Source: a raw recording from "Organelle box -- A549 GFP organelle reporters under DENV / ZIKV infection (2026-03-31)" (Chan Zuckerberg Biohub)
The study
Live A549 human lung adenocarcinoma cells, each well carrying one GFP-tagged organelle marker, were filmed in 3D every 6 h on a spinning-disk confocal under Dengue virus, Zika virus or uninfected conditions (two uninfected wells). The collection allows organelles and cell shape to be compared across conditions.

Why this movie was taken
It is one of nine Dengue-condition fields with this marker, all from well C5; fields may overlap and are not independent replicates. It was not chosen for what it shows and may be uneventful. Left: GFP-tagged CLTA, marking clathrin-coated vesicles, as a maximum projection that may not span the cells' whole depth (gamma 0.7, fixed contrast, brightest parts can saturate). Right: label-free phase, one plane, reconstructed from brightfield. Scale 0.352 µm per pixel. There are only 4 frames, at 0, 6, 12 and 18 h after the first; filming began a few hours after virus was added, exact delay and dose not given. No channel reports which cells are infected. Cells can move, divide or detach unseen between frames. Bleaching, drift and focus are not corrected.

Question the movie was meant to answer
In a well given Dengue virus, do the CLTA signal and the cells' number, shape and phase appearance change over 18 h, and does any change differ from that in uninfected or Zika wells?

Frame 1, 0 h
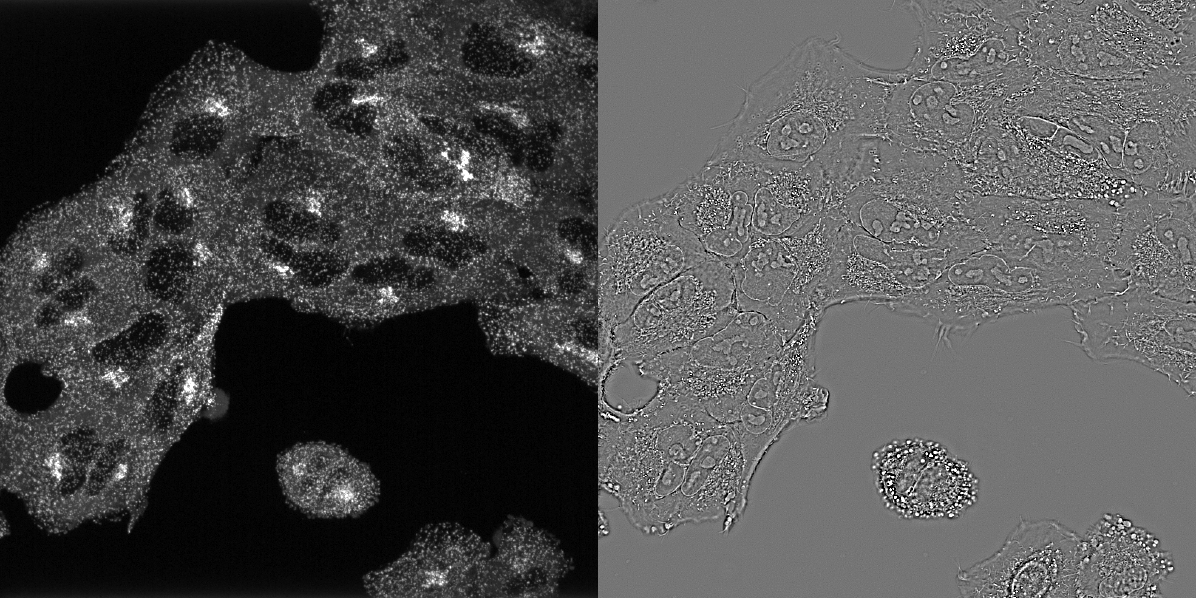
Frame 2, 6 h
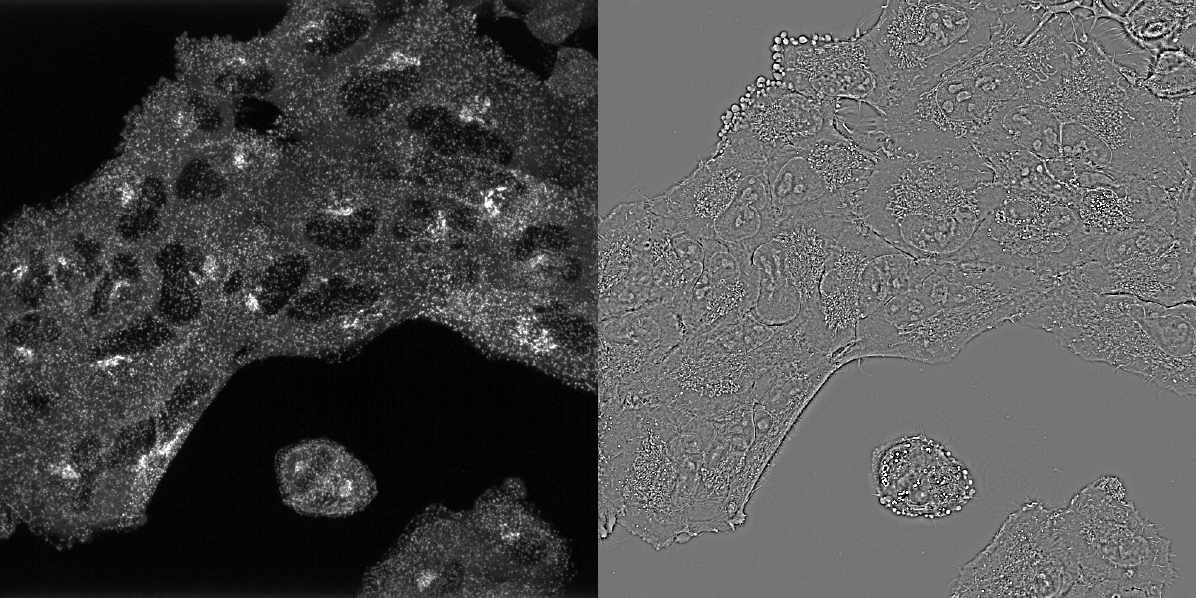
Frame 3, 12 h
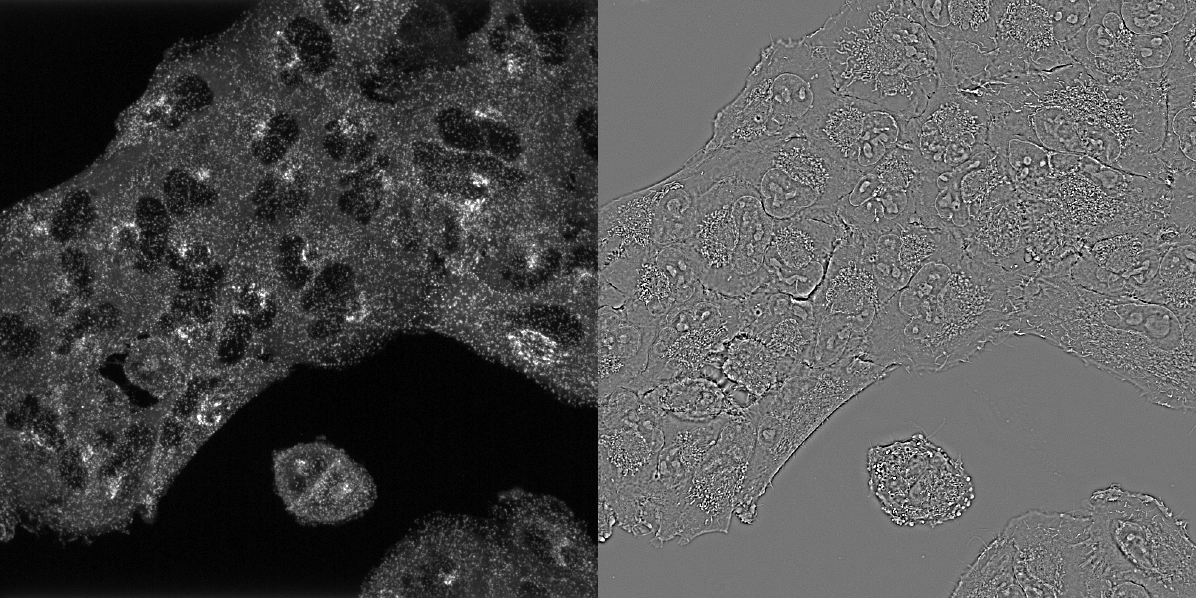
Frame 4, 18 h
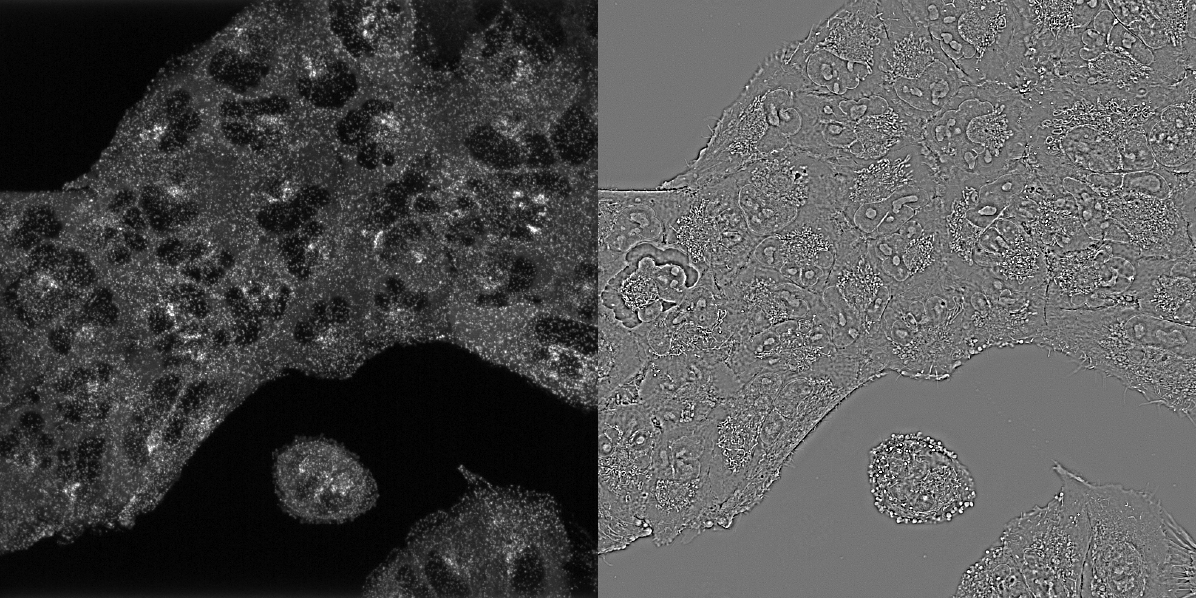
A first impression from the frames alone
Nuclei become lobed or bent around a perinuclear mass that holds the CLTA cluster. At 0 h most CLTA-excluding nuclear areas are smooth ovals. By 12 h several are notched, and by 18 h many are bean-shaped, multilobed or split. The concave side often faces a granular mass and the CLTA cluster, which suggests something beside the nucleus is pushing into it. Zika's ER-derived compartment is reported to bend nuclei this way in another cell line (PMC8699624), and Dengue gathers ER beside the nucleus (PMC10754076). The earlier limited comparison found more lobed voids in virus fields (about 65-75%) than in uninfected ones (about 25-50%). That excess depends on how voids are outlined, and each virus has one well. Crowding, overlapping cells and faulty mitosis remain open.

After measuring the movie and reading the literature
Lobed nuclei also common without virus
By 18 hours 12 of 26 nuclei scored in this Dengue field were notched or bent around a granular patch of cytoplasm, but so were 25 of 72 in uninfected fields, so the movie does not show a virus effect, although a small one is not excluded.

What could not be tested comes first: no DNA or lamin stain, no infection marker, one well per virus, and 6 h gaps that prevent following a nucleus. The cause of any indentation is therefore untested.

The first reader saw nuclei in a Dengue well turn from smooth ovals into lobed or bent shapes around a mass holding the CLTA cluster. The shapes are real: in the label-free panel, nuclear rims at 12 and 18 h are notched, bean-shaped or cupped around granular cytoplasm. GFP projection overlap can cut false notches in CLTA voids, but cannot make the phase outlines. Bent nuclei are already there at 0 h. Scoring shuffled phase tiles gave 6/20 indented at 0 h, 9/23 at 12 h and 12/26 at 18 h, not a significant rise (p=0.36). Void solidity, which separates painted beans from ovals (0.731 v 0.909), shows no significant change (p=0.44). CLTA faces the concavity in about 55% of lobed voids (chance 33%, uninfected 42-49%), without rising in this movie.

Uninfected wells have the same cupped nuclei. At 18 h eye scores are 18/44 in two Dengue fields and 25/72 in three uninfected fields (p=0.56), up from 8/34 and 7/40. The Zika field scored 3/18.

Some measurements go the other way. At one outline, strongly lobed voids are commoner in Dengue at 18 h, 29/51 v 29/85 (uncorrected p=0.012), and with edge voids excluded each virus field exceeds each uninfected one. At a stricter outline an uninfected field is highest. Density-matched differences lean slightly toward Dengue but are within about 1.4 SEM. The earlier 65-75% v 25-50% comparison probably reflects the same outline dependence (inference).

I commit to ordinary A549 nuclear irregularity (about 75%). I do not claim crowding as its cause: cell cover rises in every field, but solidity does not follow local density. A549 nuclei can become dysmorphic without virus, through vimentin after TGF-beta (PMC11647624). The nearest viral result is Zika's viroplasm bending SNB19 nuclei, with Dengue-2 compartments maturing only at 48 h (PMC8699624). Nothing new is established. A small Dengue effect is not excluded; the archive's virtual nuclear stain over all fields and markers is the right next test. No paper accompanies the record.

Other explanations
1. Dengue-induced ER compartment pushing on nuclei: about 10% as a meaningful contributor. For: Zika gives bean-shaped nuclei in SNB19 cells (PMC8699624); the cutoff-dependent excess above. Against: eye scores similar in uninfected fields; lowest eye score in the Zika field (3/18), though Zika void solidity does not agree with that low rank; Dengue compartments mature at 48 h in that paper. No infection marker, delay unknown, one well per virus.
2. Artefact of GFP voids (projection overlap, smoothing, thresholding): about 10% as the main cause. The GFP is a maximum projection and CLTA over or under a nucleus can cut a false notch; results shift with outline. It cannot make the phase outlines, which are single-plane, though a single plane through a folded nucleus can exaggerate or miss lobes.
3. Crowding: about 5% as the main cause; cover rises in every field, but local density does not predict solidity, a test weakened by poor outlines.
4. Faulty mitosis: a likely minority contribution; partitioned nuclei are present at 0 h. Not trackable.
5. Vimentin in the concavity: a possible mechanism within the ordinary explanation; untested here.

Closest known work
Nearest: PMC8699624 (opened). Zika in SNB19 astrocytoma cells makes a toroidal ER viroplasm beside a concave, bean-like nucleus by 24 h; Dengue-2 viroplasms similar but mature at 48 h. Same: bean nucleus facing a perinuclear mass. Differs: other cell line, infection marked; here uninfected fields show it too.
PMC11647624 (opened): vimentin gathers at the concave side of dysmorphic nuclei in MDA-MB-231; in A549, TGF-beta raises dysmorphia and vimentin loss largely prevents it. Same: virus-free nuclear indentation by a perinuclear structure. Differs: fixed, stained, TGF-beta-treated.
PMC10754076 (opened): flavivirus gathers ER into perinuclear compartments; passages read do not report nuclear bending.
PMC13517270 (opened): Zika NS3 compartment; word search for bean/concave/deform gave no match.
PMC9640912 (opened): live ER imaging under Dengue; passages read do not concern nuclear shape.
PMC8534263 (abstract only): lobed, indented nuclei in MDCK cells without ZO-2 or tight junctions.
Left as new: nothing established.

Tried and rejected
Void solidity at two outlines and four cutoffs: no stable virus excess. Crowding as cause: no density correlation. CLTA brightness inside concavities: usually below the surround in every field because voids darken their own concavities, so not informative. Two scripts failed on code errors and were rerun. Extra early tiles gave too few uninfected nuclei, so a larger 0 h set was scored. Single nuclei were not followed because of 6 h gaps.

